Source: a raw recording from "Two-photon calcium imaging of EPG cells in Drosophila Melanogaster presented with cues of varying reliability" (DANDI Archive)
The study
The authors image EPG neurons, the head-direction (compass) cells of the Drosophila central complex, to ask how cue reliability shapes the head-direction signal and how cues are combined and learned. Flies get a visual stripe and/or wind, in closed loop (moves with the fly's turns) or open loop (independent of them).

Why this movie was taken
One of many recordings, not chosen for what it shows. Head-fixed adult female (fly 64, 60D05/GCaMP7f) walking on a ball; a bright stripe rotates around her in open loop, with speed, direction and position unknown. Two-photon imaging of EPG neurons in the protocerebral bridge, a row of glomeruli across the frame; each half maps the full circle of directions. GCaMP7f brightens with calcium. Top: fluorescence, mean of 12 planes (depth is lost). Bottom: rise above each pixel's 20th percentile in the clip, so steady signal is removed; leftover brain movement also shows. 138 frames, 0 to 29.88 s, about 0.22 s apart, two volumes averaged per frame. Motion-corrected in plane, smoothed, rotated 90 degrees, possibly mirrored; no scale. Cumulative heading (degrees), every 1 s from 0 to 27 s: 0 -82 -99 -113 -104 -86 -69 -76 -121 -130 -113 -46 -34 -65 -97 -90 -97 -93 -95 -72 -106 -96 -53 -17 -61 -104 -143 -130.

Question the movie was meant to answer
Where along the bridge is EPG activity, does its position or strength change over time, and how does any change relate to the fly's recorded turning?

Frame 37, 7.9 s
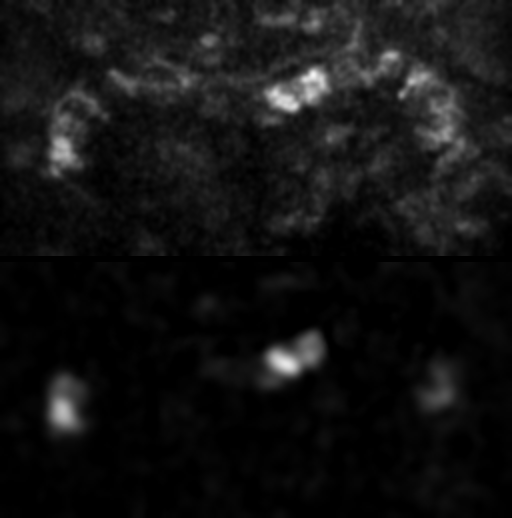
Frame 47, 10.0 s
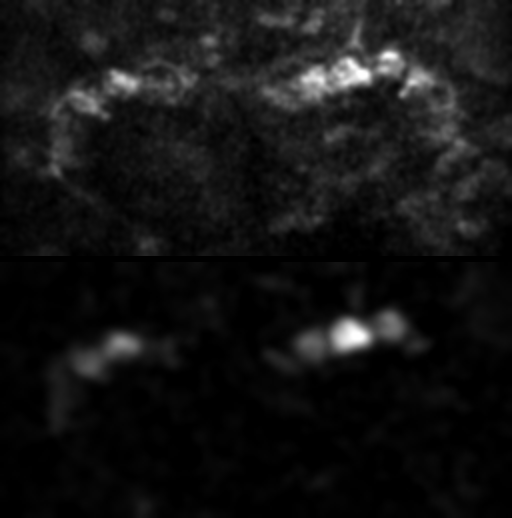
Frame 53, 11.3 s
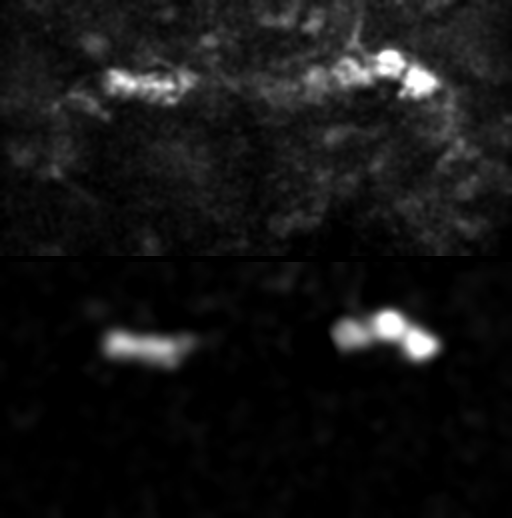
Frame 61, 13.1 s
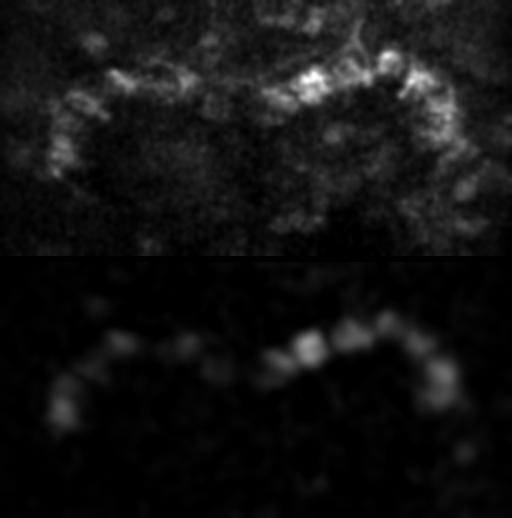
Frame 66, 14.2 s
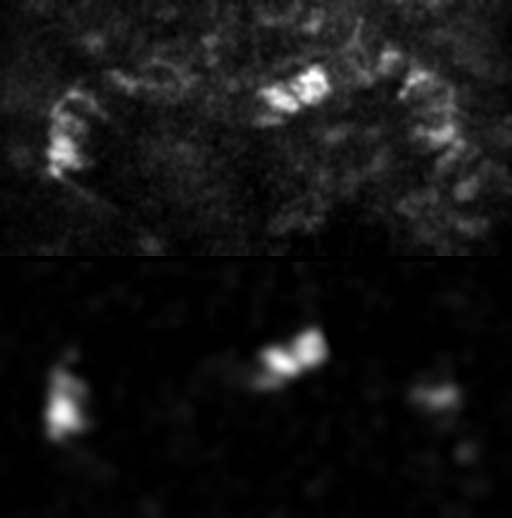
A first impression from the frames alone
The bump takes a small backward step after every lateral peak, whatever the fly does. Seen: after the fifth glomerulus peaks, the third and then the second regain activity and the bump edges medially at about 6.3, 11.8, 17.6, 23.8 and 29.4 s. The dimmer half follows in register. This happens with almost no turning at 17.6 s and during a large turn at 23.8 s. At 24.4 s the bump reverses again and goes on laterally, so the retreat is not always the start of a medial return. Inference: a stripe turning one way should not pull the bump backward. Candidates are a stripe that itself reverses, visual input with two peaks, a rebound as adapting or depressed synapses at the fifth site weaken, or a pull from a remembered offset.

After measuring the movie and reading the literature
Fly compass steps backward once per stripe lap
As a bright stripe circled one fly about every 5.8 seconds, the activity bump in its compass neurons slipped back 17-53 degrees at nearly the same moment of each of five scorable laps, for a reason that this recording cannot settle.

The test that would settle the cause, aligning each retreat to stripe azimuth at several speeds and in both directions, cannot be run: the files hold no stripe trace. What follows is a confirmed pattern in one fly with an inferred cause.

The bump does step backward. After 5 of 5 scorable lateral peaks, phase falls 17-53 degrees in the right half of the bridge and 30-72 in the left, against plateau noise of 5.4 degrees per frame. Four normalisations keep it. The outer site dims while the third and fourth regain activity, so this is movement rather than fading. A scan of the whole movie with one rule found nine backward runs: six after lateral peaks (the first too weak to score), two medial returns, and one during an amplitude collapse.

The step keeps time with the stripe's lap. Onsets scatter by 0.08 s about a regular interval, less than one frame, although they were read by eye. The pattern folds best at 5.73 s, near the 6 s expected at 60 degrees per second, a speed listed in Methods. A reversing stripe is unlikely. Net turning was -7, +12, -2 and -44 degrees for four retreats and is unknown for the fifth, so no single turn explains them; heading every 1 s could hide brief turns.

The retreat does not fix what comes next. Two were followed by a return, one by a clear forward wrap, one by a probable wrap, and one is cut off. Four of five show a re-advance, one resting on the last frame.

It does not clearly repeat: 0 of 4 other open-loop movies show a retreat with re-advance. Fly 30 is a fair negative, fly 64's second movie is too coarse, fly 66 could not be tracked, and fly 63's backward starts may just be the beginning of its returns. My earlier use of whole-turn laps as evidence for trapping is withdrawn: phase-locking alone produces it, and 8 of 30 fast laps have steps too large to unwrap safely.

I favour an uneven visual pull along the stripe's path, at about even odds. A toy model with a second pull can give mixed laps and retreats, but noise alone gives retreats in 48% of laps and a blind rear with noise in 81%, so the toys do not discriminate. Adaptation at the outer site fits 4 of 5 laps equally well, at 0.66 s after arrival; the fifth took 1.09 s. Self-motion tests disagreed across movies.

Plane averaging may distort step size but should not create a lap-locked reversal in both halves, and the clip is the whole file. The nearest opened paper reports imperfect following of an open-loop bar, not a locked backward step. Extended Data Fig. 7 of the source, unseen, may show one.

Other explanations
1. Adaptation or synaptic depression at the R6 site (about 25%). For: delay from R6 half-rise to retreat is 0.66 s in 4 of 5 laps. Against: 1.09 s in the fifth. One speed cannot separate delay from azimuth; not excluded.

2. Self-motion (about 12%). For: in the closed-loop movie falling heading goes with rightward bump movement (r = -0.92 at 0.3 s), so a brief positive turn could push it back and 1 s sampling could miss it. Against: near-zero net turning at 6-7 and 17-18 s; -44 deg at 23-24 s has the wrong sign. As a bias on wrap versus return: consistent in 4 main laps, absent in fly 63 (rho 0.04), rho -0.57 (p = 0.04) in fly 64's second movie. Inconclusive.

3. Stripe reverses (about 5%). Methods give rotation at 30-200 deg/s and mention no reversal; periods of 5.73, 3.82 and 1.94 s fit 60, 90 and 180 deg/s with the time base 3-5% short.

4. Artefact (about 5%). Gain: no. Saturation: up to 699 pixels at 250 or above, which would flatten rather than create a step. Calcium decay alone: no, because R3 and R4 rise. Projection: the mean of 12 planes can mix neighbouring glomeruli and distort step size, but should not make a lap-locked reversal in both halves. Averaging two volumes (0.22 s) blurs onsets. The clip is the whole file (276 of 276 volumes), not a chosen excerpt.

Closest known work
Nearest opened: PMC9729112 (Fisher 2022; passages read). Same: EPG imaging with an open-loop bar (about 18 deg/s), imperfect following measured as mutual information per lap and changed by learning; bar positions of 150-210 deg excluded as unseen. Left as new: a backward step at one lap phase, 5 of 5 scorable peaks in one fly. PMC11262797 (passages read): adaptation makes a place-cell model bump sweep back and forth around a moving input; it differs in system and in being a free-running theta-scale oscillation. PMC5306390, PMC5328262, PMC11365315: abstracts only. PMC4704792, PMC7753972 and PMC8115876 were not in the open collection, so the most relevant EPG visual-map papers remain unchecked.

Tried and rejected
Withdrawn from my first version: (a) 'laps advance by 0 or 360 deg, 30 of 30' as evidence of trapping. A bump that revisits the same place at the same stripe phase must give a whole number of turns, so this only restates locking; the choice of 0 or 1 turn is also ambiguous in 3 of 15 (other5) and 5 of 15 (other2) laps, where one frame-to-frame step is at least 140 deg. (b) Fly 63 as a repeat: its retreat has no re-advance, and the 12 deg limit for wrapping laps was too low (one lap falls 17). (c) Lap 1 of the main movie: its direction passes through frames at 5% of median amplitude. Also rejected: gain as cause; dipolar map alone; constant pull of 0.5 or more plus a blind rear (99-100% trapped); heading as predictor across movies.

